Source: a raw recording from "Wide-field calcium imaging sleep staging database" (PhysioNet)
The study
A collection of GCaMP recordings of 12 mice at 16.81 Hz, in 10 s epochs that the authors scored as wake, NREM sleep, REM sleep or artefact.

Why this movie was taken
It is one recording of many in a sleep-staging collection, not chosen for what it shows, and may be uneventful; this minute was picked to hold a change of scored state if there was one. It shows live widefield calcium imaging of the whole dorsal cortex of mouse Ms3, as the authors processed it. Authors' scores: 0-20 s NREM, 20-30 s awake, 30-50 s NREM, 50-60 s awake. Single panel; the front of the brain appears to be up; outside the brain is black. Mid-grey is baseline, white +1.7%, black -1.7%, with one contrast for the whole movie, set separately from other movies. The whole-brain mean appears to have been removed, so shared slow waves are hidden and regions can look opposed. Single cells are not resolved. 504 frames cover 0 to 60 s (about 0.12 s each), each the mean of 2, enlarged 4-fold. Scale, exact genotype and any stimulus are not stated.

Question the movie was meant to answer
How is calcium signal distributed over the dorsal cortex through this minute, and does its pattern or timing differ between epochs scored as NREM sleep and as awake?

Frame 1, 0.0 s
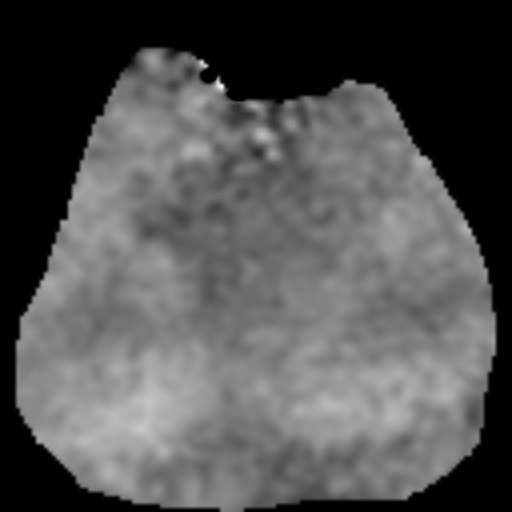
The mouse's dorsal cortex is seen from above: two mirror-image hemispheres with frontal and motor areas at the front, somatosensory areas at the sides, visual areas behind and retrosplenial cortex along the posterior midline. GCaMP brightens when calcium enters active cells, so each patch sums the spiking and synaptic activity of many cells, probably mostly excitatory neurons and their processes, though the genotype is not given. In other work, cortical neurons in NREM sleep alternate between depolarised, firing up states and silent down states that often sweep across cortex, whereas acetylcholine and noradrenaline on waking favour more desynchronised, region-specific activity. This minute alternates between the two scored states, so it can test whether regional patterns change with them. With the whole-brain mean apparently removed, only departures from the shared signal remain.

The animal is scored as being in NREM sleep. Posterior cortex, probably visual and neighbouring parietal areas, sits modestly above the mean in both hemispheres, while medial frontal-motor cortex and the posterior midline sit below it. The rough bilateral match suggests coupled activity, plausibly through callosal and shared thalamic input. The small paired light and dark spots at the anterior midline are more likely vessel or motion residue than neuronal activity. One frame cannot show whether a wave is travelling.

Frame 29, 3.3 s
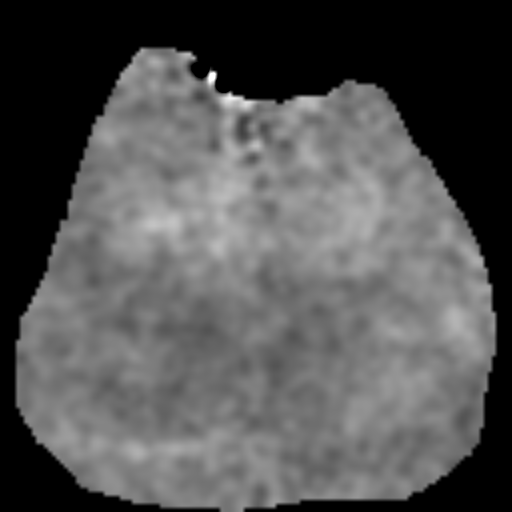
Within the same NREM-scored epoch, the cortex reverses its front-to-back balance. The posterior excess more than halves by 0.6 s and is gone by about 1.5 s, while medial motor cortex climbs above the mean from about 1 s; by 3.3 s frontal-motor areas of both hemispheres lie above the mean, more so in one, while medial parietal and retrosplenial cortex lie below. Frontal and posterior networks are probably entering active and silent phases at different times, as in NREM slow waves that are local or travel. With the mean removed, though, a frontal rise alone could push posterior cortex below baseline, and no continuous wavefront is visible between the two patterns.

At 1.1 s the posterior margin of one hemisphere, near visual cortex, drops sharply in a single frame and turns bright in the next, 0.12 s later, as a thin strip brightens along the other hemisphere's margin and fades over about a second. A drop that reverses sign this fast, with a sharp edge, fits brain or vessel movement, not a down state of visual neurons. The anterior midline spots keep changing without spreading, which supports the artefact reading.

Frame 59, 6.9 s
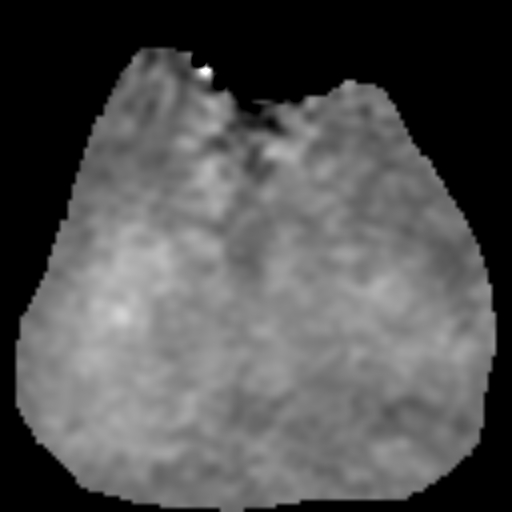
Still in NREM-scored sleep, the cortex shifts its relative activity from frontal-motor areas toward the lateral, probably somatosensory, areas. Medial motor cortex stays above the mean until about 6.3 s, and medial parietal and retrosplenial cortex stay low until about 5.7 s. A patch of probable visual cortex in one hemisphere dips at 4.1-4.5 s and has recovered by 4.8 s, which could be a brief local down state. Lateral cortex sits slightly high on both sides from about 4.5 s; it then rises further only in that same hemisphere, reaching back toward visual cortex by 6.9 s, while the opposite lateral cortex slips below the mean from 6.2 s. The anterolateral frontal areas and the opposite posterior cortex also fall.

The shift takes one to two seconds, so it probably reflects slow drift in which networks are most active rather than one slow wave. Its growing asymmetry suggests that the hemispheres are only loosely coupled here, though mean removal exaggerates opposition. The streaks at the frontal pole by 6.9 s fit slight brain movement.

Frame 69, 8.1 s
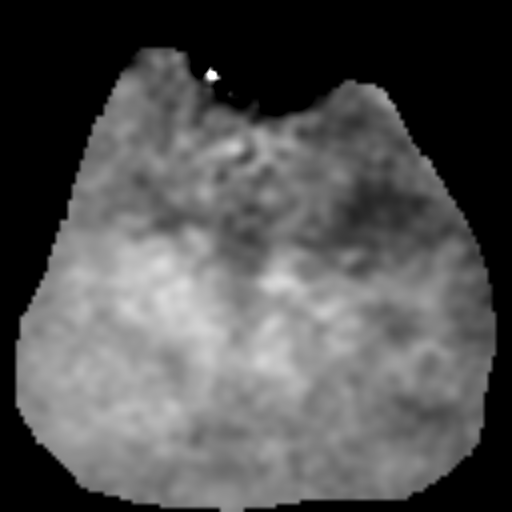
During this NREM-scored stretch, frontal-motor cortex falls below the mean in both hemispheres while somatosensory, parietal and retrosplenial cortex rise above it, a clear front-to-back split. The change begins around 6.7 s and builds for about 1.4 s, faster in its second half: by 8.1 s parietal-somatosensory cortex reaches about +0.9% in the hemisphere of the earlier lateral rise, and the opposite anterolateral frontal-motor cortex about -0.7%. In that opposite hemisphere the low shifts forward and inward: lateral cortex is lowest at 7.4 s and has largely recovered by 8.1 s, when anterolateral motor cortex is lowest.

This order fits neighbouring groups of neurons entering and leaving down states one after another, with GCaMP's decay smoothing each onset. Mean removal could instead turn a posterior up state into part of the frontal drop, but not into this sequence. Medial parietal and anterior retrosplenial cortex, low earlier, now brighten on both sides of the midline, so they no longer simply follow the frontal areas. The shared boundary suggests stronger interhemispheric coupling than at 6.9 s, though the depth remains unequal.

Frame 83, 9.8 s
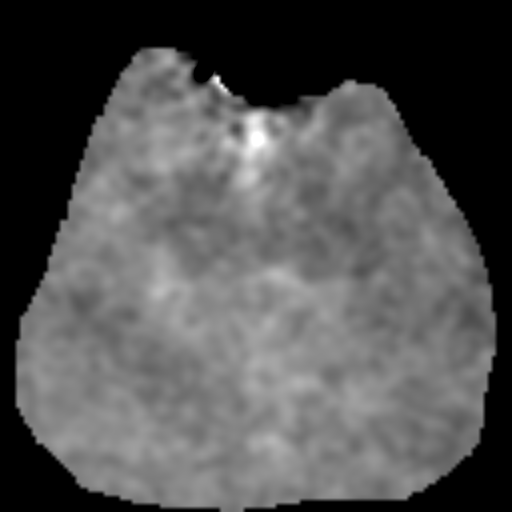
During this NREM-scored stretch, the low-activity zone continues back and inward through motor cortex, then dissolves. Anterior frontal and anterolateral areas recover first, from 8.3 to 8.8 s, while medial motor cortex deepens into a nearly symmetric band across both hemispheres, lowest at 8.9 s at about -0.6 to -0.7%. This fits a down state recruiting medial motor neurons as more anterior neurons resume firing, now matched across the midline, probably through callosal and thalamic coupling. Lateral, anterolateral and medial areas thus reach their lows in turn over about 1.5 s. The low stops at medial parietal and retrosplenial cortex, which stay high, so any travel is local; staggered recovery could look similar.

A second low appears at the same time in posterolateral cortex of the hemisphere that led the frontal fall, about -0.5% from 8.4 to 9.0 s with no match opposite, so posterior areas are not uniformly active.

From 9.2 to 9.8 s the band and the posterior excess fade together, leaving cortex nearly uniform. Regions have become more alike, but mean removal hides whether they are jointly active or silent. The bright frontal midline spot vanishes and returns within about 0.3 s, which favours vessel or motion signal over calcium.

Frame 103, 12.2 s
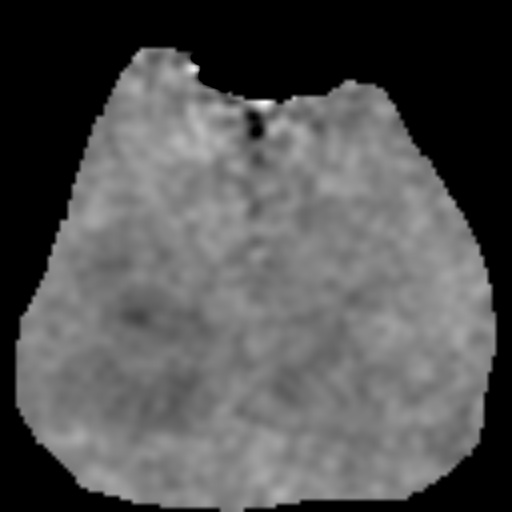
During this NREM-scored stretch, the cortex stays only weakly differentiated, but its relative low moves from frontal-motor to posterior areas. One hemisphere's lateral, probably somatosensory, cortex already sits slightly low at 9.8 s, deepens by 10.6 s and stays low past 11.3 s with no equal partner opposite. Medial parietal and retrosplenial cortex, still high at 10.1 s, reach the mean by about 10.5 s and slip just below it from 11.0 s. By 12.2 s the low is patchy, spanning parietal and medial visual cortex in the first hemisphere and fainter opposite.

A low lasting more than a second far outlasts a typical single down state, which in sleeping rats averages about 0.2 s [PMC6554409], so it probably reflects reduced average firing or repeated, blurred down states; more activity elsewhere could also produce it after mean removal.

At 11.2 s the posterior margin opposite the first hemisphere turns dark for one frame, then sharp light and dark bands cross both hemispheres at 11.3-11.4 s and are gone by 11.8 s. The dark-then-bright sequence repeats that at 1.1 s and suggests another small brain or vessel movement.

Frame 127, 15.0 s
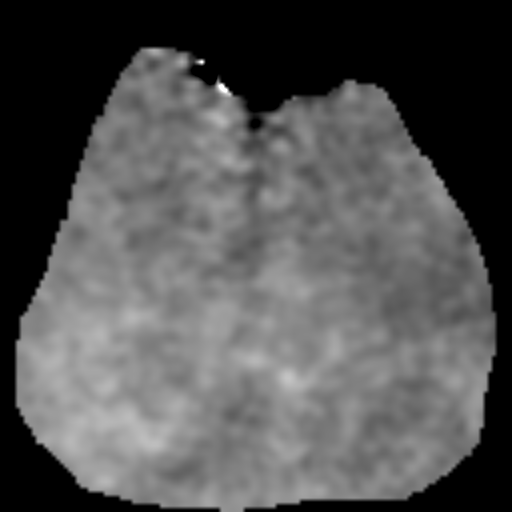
During this NREM-scored stretch, posterior cortex falls into a deep, bilateral relative low that recovers from back to front. The low strengthens from 12.2 to 13.3 s across parietal, neighbouring somatosensory and visual areas, reaching about -0.4 to -0.6%, while medial motor cortex rises to about +0.5% on its stronger side. Visual cortex of the first hemisphere then swings from -0.6% at 13.2 s to about +0.5% at 13.8 s, and both visual areas stand clearly above the mean until 14.0 s. Parietal cortex follows at about 13.7-13.9 s and the somatosensory band last, near 14.1 s, on both sides. Visual neurons probably enter an up state and resume firing before those farther forward, as in a slow wave whose recovery runs opposite to the 8-9 s event. A late frontal-to-posterior shift in the subtracted mean could mimic part of this, but not the graded order.

By 15.0 s the first hemisphere's posterolateral cortex sits above the mean and the opposite lateral cortex below it, so hemispheric symmetry has loosened again.

From 13.6 s a dark frontal midline streak grows, deepest near 14.0 s, and branches like a vein by 14.5 s, probably blood-volume change or movement around the sagittal sinus, supporting the vascular reading of the frontal midline spots.

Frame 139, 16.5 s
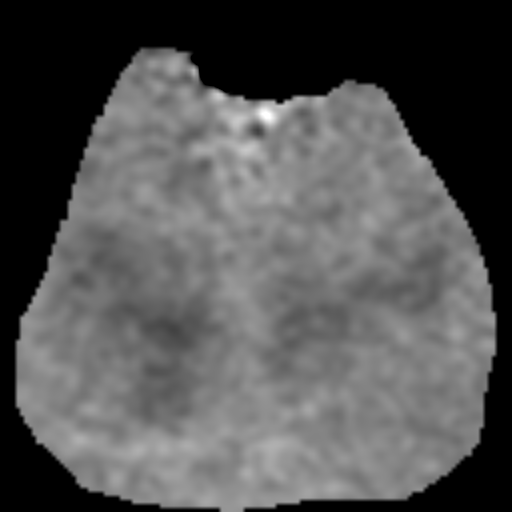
During this NREM-scored stretch, parietal and somatosensory cortex returns to a relative low, beginning laterally and then involving medial areas. Medial and parietal areas sit slightly above the mean at 15.5 s, while the lateral somatosensory low first seen opposite the first hemisphere persists. That low gains a weaker partner in the first hemisphere by 15.7 s. Parietal cortex of the first hemisphere dips at 16.0 s, eases at 16.2 s, then deepens by 16.5 s with a shallower match opposite, while the midline stays near the mean. Neurons there probably reduce firing in a local, bilateral down state about 3 s after the previous one, involving many of the same areas. The interrupted onset argues against a smoothly travelling wave, and a changing subtracted mean could contribute.

The first hemisphere's posterolateral excess fades as a narrow bright strip along the posterior margin peaks at 15.7 s. Broad visual activity may contribute, but the strip's sharp edge fits vessel or movement signal. The dark midline streak is gone by 15.5 s, consistent with its vascular reading.

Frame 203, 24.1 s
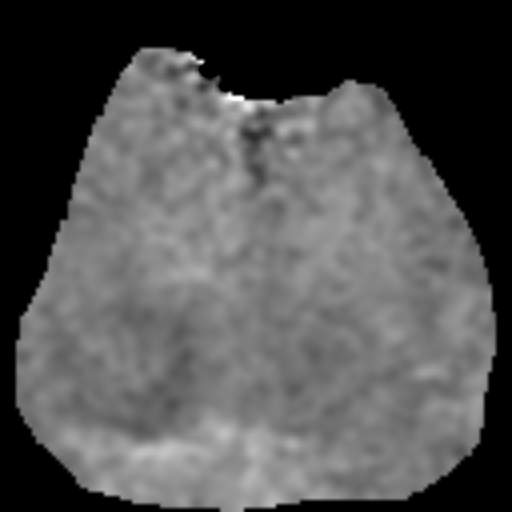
The cortex enters the awake-scored epoch at 20 s without an abrupt new pattern. Still in NREM-scored sleep, the bilateral posterior low deepens to 17.0 s and then recovers from back to front, visual cortex by about 17.1 s, medial parietal by 17.4 s and lateral somatosensory near 18 s, repeating the order seen near 13.5 s, while medial motor cortex is high on both sides at 17.8 s. By 19.0 s regions are nearly alike. From about 20.0 s a new low builds across parietal and neighbouring visual-somatosensory areas, strongest in the first hemisphere and deepest near 21.5 s, while frontal-motor cortex stays high. It holds without a break until 23.1 s and is weak by 24.1 s, except in the first hemisphere's visual cortex.

Arousal or movement may be favouring frontal-motor networks, but behaviour is not shown and the 13 s NREM-scored low looked similar, so this pattern does not by itself mark waking. Three unbroken seconds suggest lower relative firing rather than one down state, though mean subtraction or incompletely corrected blood-volume change could contribute.

The posterior margin opposite the first hemisphere darkens for one frame at 20.4 s and again, more strongly, at 23.3 s, turning bright at once each time. These look like brain or vessel movement, plausibly body movements of the awake mouse. The recurring midline streak still looks vascular.

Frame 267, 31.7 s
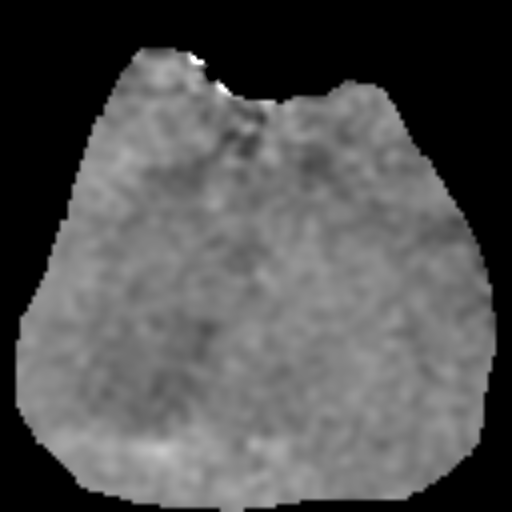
While scored awake, the cortex returns to a frontal-high, posterior-low balance. From 24.6 to 28.1 s medial motor cortex is above the mean and parietal cortex is low on both sides, with visual cortex low only in the first hemisphere; the low wavers, weaker near 26.6 s and stronger at 27.9 s, but never lifts. Its hold fits a waking bias toward motor networks, perhaps during movement, and sustained lower firing rather than separate dips, though mean subtraction could exaggerate it.

At 28.2-29.2 s the balance shifts. Parietal cortex returns to the mean, medial motor cortex dips at 28.7 s and anterolateral frontal-motor cortex, mainly opposite the first hemisphere, at 29.1 s, while the first hemisphere's lateral cortex rises. The motor low resembles the NREM-scored event near 8 s, though here the medial area leads, so the mouse may be drifting toward sleep before the 30 s boundary. Visual cortex of the first hemisphere does not take part in this recovery: it stays below the mean, to about -0.5% at 29.6 s, with no match opposite. Once scored NREM, regions differ only weakly, and this one-sided visual low persists more faintly to 31.7 s.

The frontal midline streak flips from dark at 26.6 s to bright near 29.5 s, still bright at 30.1 s, probably vascular.

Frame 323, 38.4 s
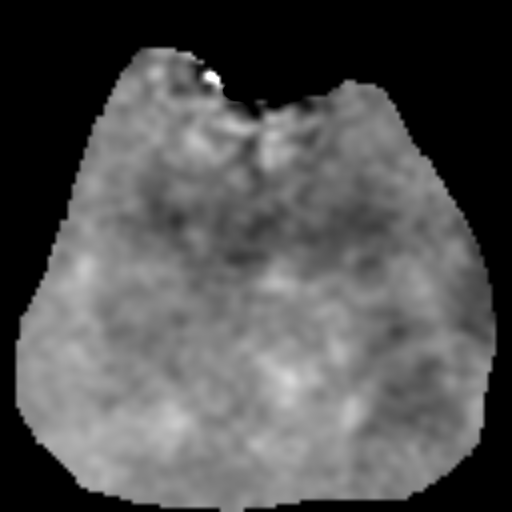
In this NREM-scored stretch, the cortex reverses its front-to-back balance as activity returns from back to front. Medial motor cortex is high on both sides at 34.0 s while parietal cortex and the first hemisphere's visual cortex are low. By 36.1 s that visual area is leaving the low it has held since about 20 s, and the low concentrates in the same hemisphere's somatosensory-parietal cortex. Visual cortex then brightens on both sides to about +0.5% at 37.0 s and again, mainly in the first hemisphere, at 37.7 s; somatosensory-parietal cortex climbs back to the mean by about 38.0 s; and medial motor cortex falls through the mean at 37.6 s into a bilateral band like that at 8.9 s by 38.4 s, with a separate posterolateral low opposite the first hemisphere.

Posterior neurons probably regain firing before frontal ones quieten, echoing the back-to-front recoveries near 13.5 and 17.5 s. Spread over about 2 s, this is slow for a single slow wave and could join separate local up and down states; mean subtraction may add to the reversal.

The motor-high, posterior-low pattern at 34.0 s weakens my earlier idea that it reflects a waking bias. The branching frontal midline streak still looks vascular.

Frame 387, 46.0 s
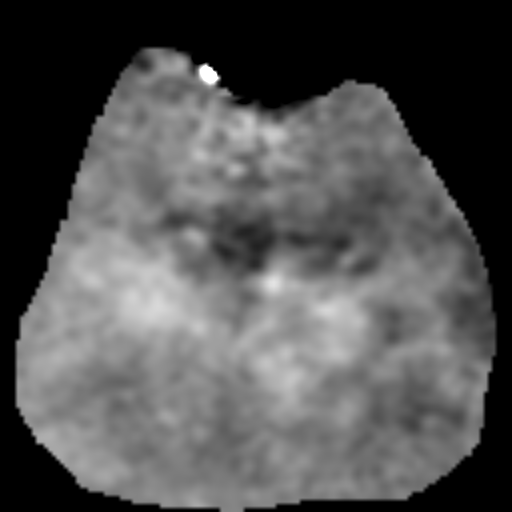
In this NREM-scored stretch, medial motor cortex stays below the mean on both sides from 38.2 to 46.0 s, easing nearly to the mean around 44 s, while the areas behind it take turns being most active. Nearly 8 s is far too long for one down state, so motor neurons are probably firing less on average or falling silent repeatedly. Sustained posterior activity could create the same low after mean removal, and slow blood-volume change could add to it.

Behind the band, somatosensory-parietal cortex rises at 38.8 and 39.9 s, then the first hemisphere's posterior parietal-visual cortex at 40.9 s. At 41.5-41.8 s medial parietal cortex leaps by about 0.7% on both sides together with visual cortex of the first hemisphere only; that hemisphere's somatosensory cortex follows about a quarter of a second later. Opposite visual cortex stays near the mean and posterolateral cortex there falls to about -0.5%, so the hemispheres uncouple in visual areas. This fast onset fits a local up state; it fades by 43.9 s. By 46.0 s the excess is again somatosensory-parietal, visual cortex is nearer the mean and the motor low is deepest at the midline. In other mice, NREM cortex swings between such an occipital-high, sensorimotor-low pattern and its opposite [PMC9653484].

Fine light-dark edges along the band's rear margin, fixed in place as at 8-9 s, suggest some vessel contribution.

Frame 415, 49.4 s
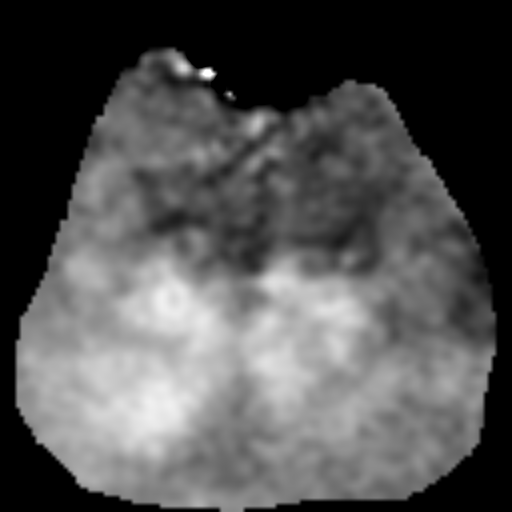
Just before the awake-scored boundary, the NREM-scored cortex develops a strong front-to-back split. Medial motor cortex stays low while the somatosensory-parietal excess persists on both sides and waxes and wanes: it peaks at 46.9 s, dims only modestly by 47.6 s, peaks again near 48.0 s mainly in one hemisphere and is weakest at 48.7 s. These pulses probably reflect local groups of neurons moving in and out of more active phases.

Visual cortex of that hemisphere rises from about 48.6 s. By 49.4 s parietal-somatosensory cortex is bright on both sides, visual cortex strongly so, near +1.2%, only in that hemisphere, and the motor low has spread forward into frontal areas. A rise within 0.6 s fits a posterior up state, perhaps alongside a frontal down state as near 8 s, though mean removal could create the frontal fall. Arousal may already be starting, since scoring uses 10 s blocks; in other mice an occipital-high, sensorimotor-low pattern is commoner before brief arousals from NREM [PMC9653484]. The 8 s resemblance means this pattern alone cannot show it. The motor low, now about 11 s old, still suggests reduced average firing or slow blood-volume change.

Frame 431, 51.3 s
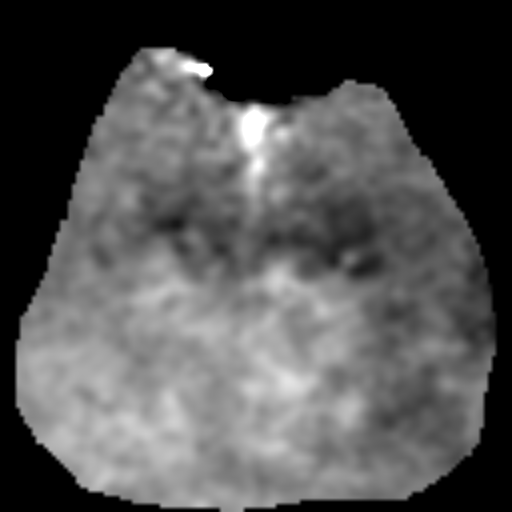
The cortex carries its front-to-back split across the awake-scored boundary, then begins to relax, with no abrupt switch at 50 s. Parietal cortex is brightest at 49.7-50.1 s, about +1.0 to +1.3%. The motor low narrows as anterior frontal areas of one side recover toward the mean, while its rear part reaches about -1.0% and stays there from 50.2 to 50.8 s. By 51.3 s both have eased, parietal cortex to roughly half its peak and motor cortex by about a third. This recalls the anterior-first recovery near 8-9 s and fits frontal neurons regaining activity before medial motor neurons, though a changing subtracted mean could contribute. The split's rear border stays put, arguing against a wave crossing it.

The hemispheres diverge posteriorly: visual cortex stays high where it was bright at 49.4 s, while opposite posterolateral cortex drops from 49.5 s, is lowest around 50.0-50.7 s near -0.9% and partly recovers. This could be a local down state or weaker input on that side. Waking may be evening out regional activity, but NREM-scored splits also faded.

The frontal midline streak brightens and lengthens from 50.3 s, probably blood-volume change or movement, perhaps linked to arousal.

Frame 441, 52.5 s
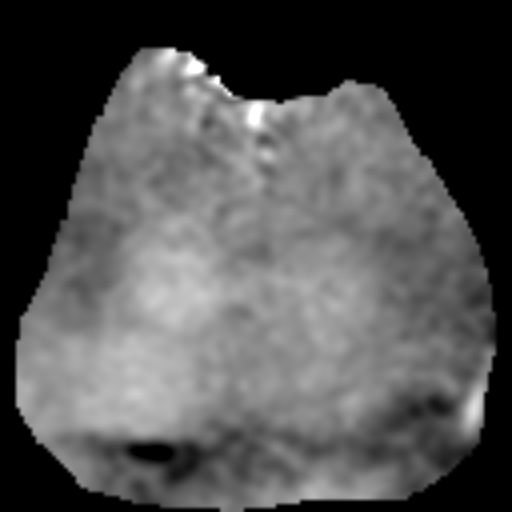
In this awake-scored stretch, the cortex dissolves most of its front-to-back split. Medial motor cortex climbs steadily on both sides, from about -0.7% at 51.2 s to about -0.2% by 52.2 s, nearly ending a relative low seen since 38.2 s, while the parietal excess softens and opposite posterolateral cortex recovers. Motor neurons probably regain average firing as arousal evens out regional activity, though fading slow blood-volume change or a shifting subtracted mean could do the same.

A weaker medial-to-lateral contrast replaces the split: from about 51.6 s lateral, probably somatosensory, cortex sits low in the hemisphere with the bright visual cortex too, joining the opposite lateral cortex, low since about 49.4 s. Medial somatosensory-parietal cortex stays high, more strongly by 52.5 s in the hemisphere with the bright visual cortex. Limb areas may be more active than face areas if the mouse is moving.

At 52.4-52.5 s a sharp dark band abruptly crosses the posterior margin of both hemispheres, with a bright strip at one edge. It resembles the 11.3 and 23.3 s events and fits brain or vessel movement, plausibly a body movement on waking, better than silenced visual neurons. Motor cortex rises just above the mean only during this event, so that last step may be movement too.

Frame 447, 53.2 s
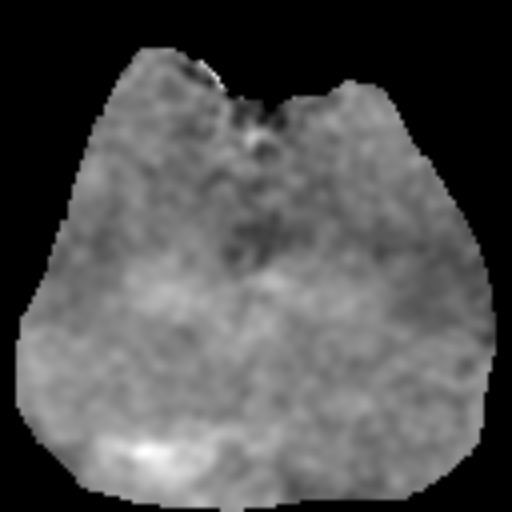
In this awake-scored stretch, the cortex loses most of its posterior asymmetry. Visual and neighbouring parietal cortex, high on one side since 49.4 s, settles toward the mean by about 53.0 s, within about 0.3% of the other hemisphere, while the medial somatosensory-parietal excess weakens but persists on both sides. Neurons there are probably leaving a shared active phase as GCaMP decays, which fits waking evening out regional activity, though NREM-scored patterns faded similarly. Lateral somatosensory cortex stays low, more so in the other hemisphere. Medial motor cortex, lifted during the dark-band event, falls back to about -0.3% on both sides, so the front-to-back split survives in weak form.

The dark posterior band is gone by 52.8 s, and a bright strip grows along the same margin in the first-bright hemisphere to 53.2 s. This reversal, while visual cortex just ahead dims, supports brain or vessel movement over visual firing.

A small midline low appears at 52.6 s between the motor areas and mostly persists, with a bright spot just behind. Medial motor neurons may be quieter, but the paired signs and the frontal streak's simultaneous bright-to-dark flip favour midline vessels or movement.

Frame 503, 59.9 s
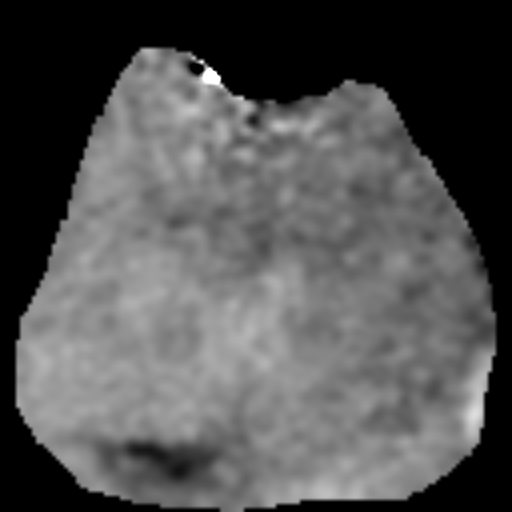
In this awake-scored stretch, the cortex stays weakly differentiated while its relative low moves from lateral somatosensory to motor areas. Lateral cortex remains low on both sides to about 55.5 s, deeper, about -0.6%, opposite the hemisphere whose visual cortex was bright at 49.4 s. It then rises, above the mean in that bright hemisphere by 56.5 s and to the mean opposite by 57 s, as a weak motor band, about -0.2 to -0.3%, spans the midline from 55.9 s. By 57.6-58.5 s the low is strongest in anterolateral motor cortex on the deeper side, and it has mostly faded by 59.9 s. Motor neurons are probably firing relatively less for about 3 s. The lows follow one another from lateral to medial to anterolateral cortex, an order unlike that at 7-9 s, so a fixed direction of travel is unlikely, and mean removal may contribute. The band's return while scored awake weakens my suggestion that arousal ended the earlier motor low.

By 59.9 s a mild side-to-side imbalance remains. The posterior strip, still bright at 55.5 s and dimmer by 57.5 s, turns sharply dark at 59.6 s, while a bright strip edges the opposite lateral margin, favouring movement or vessel signal.

Across the minute, similar patterns occur in both states, so none clearly marks waking here.

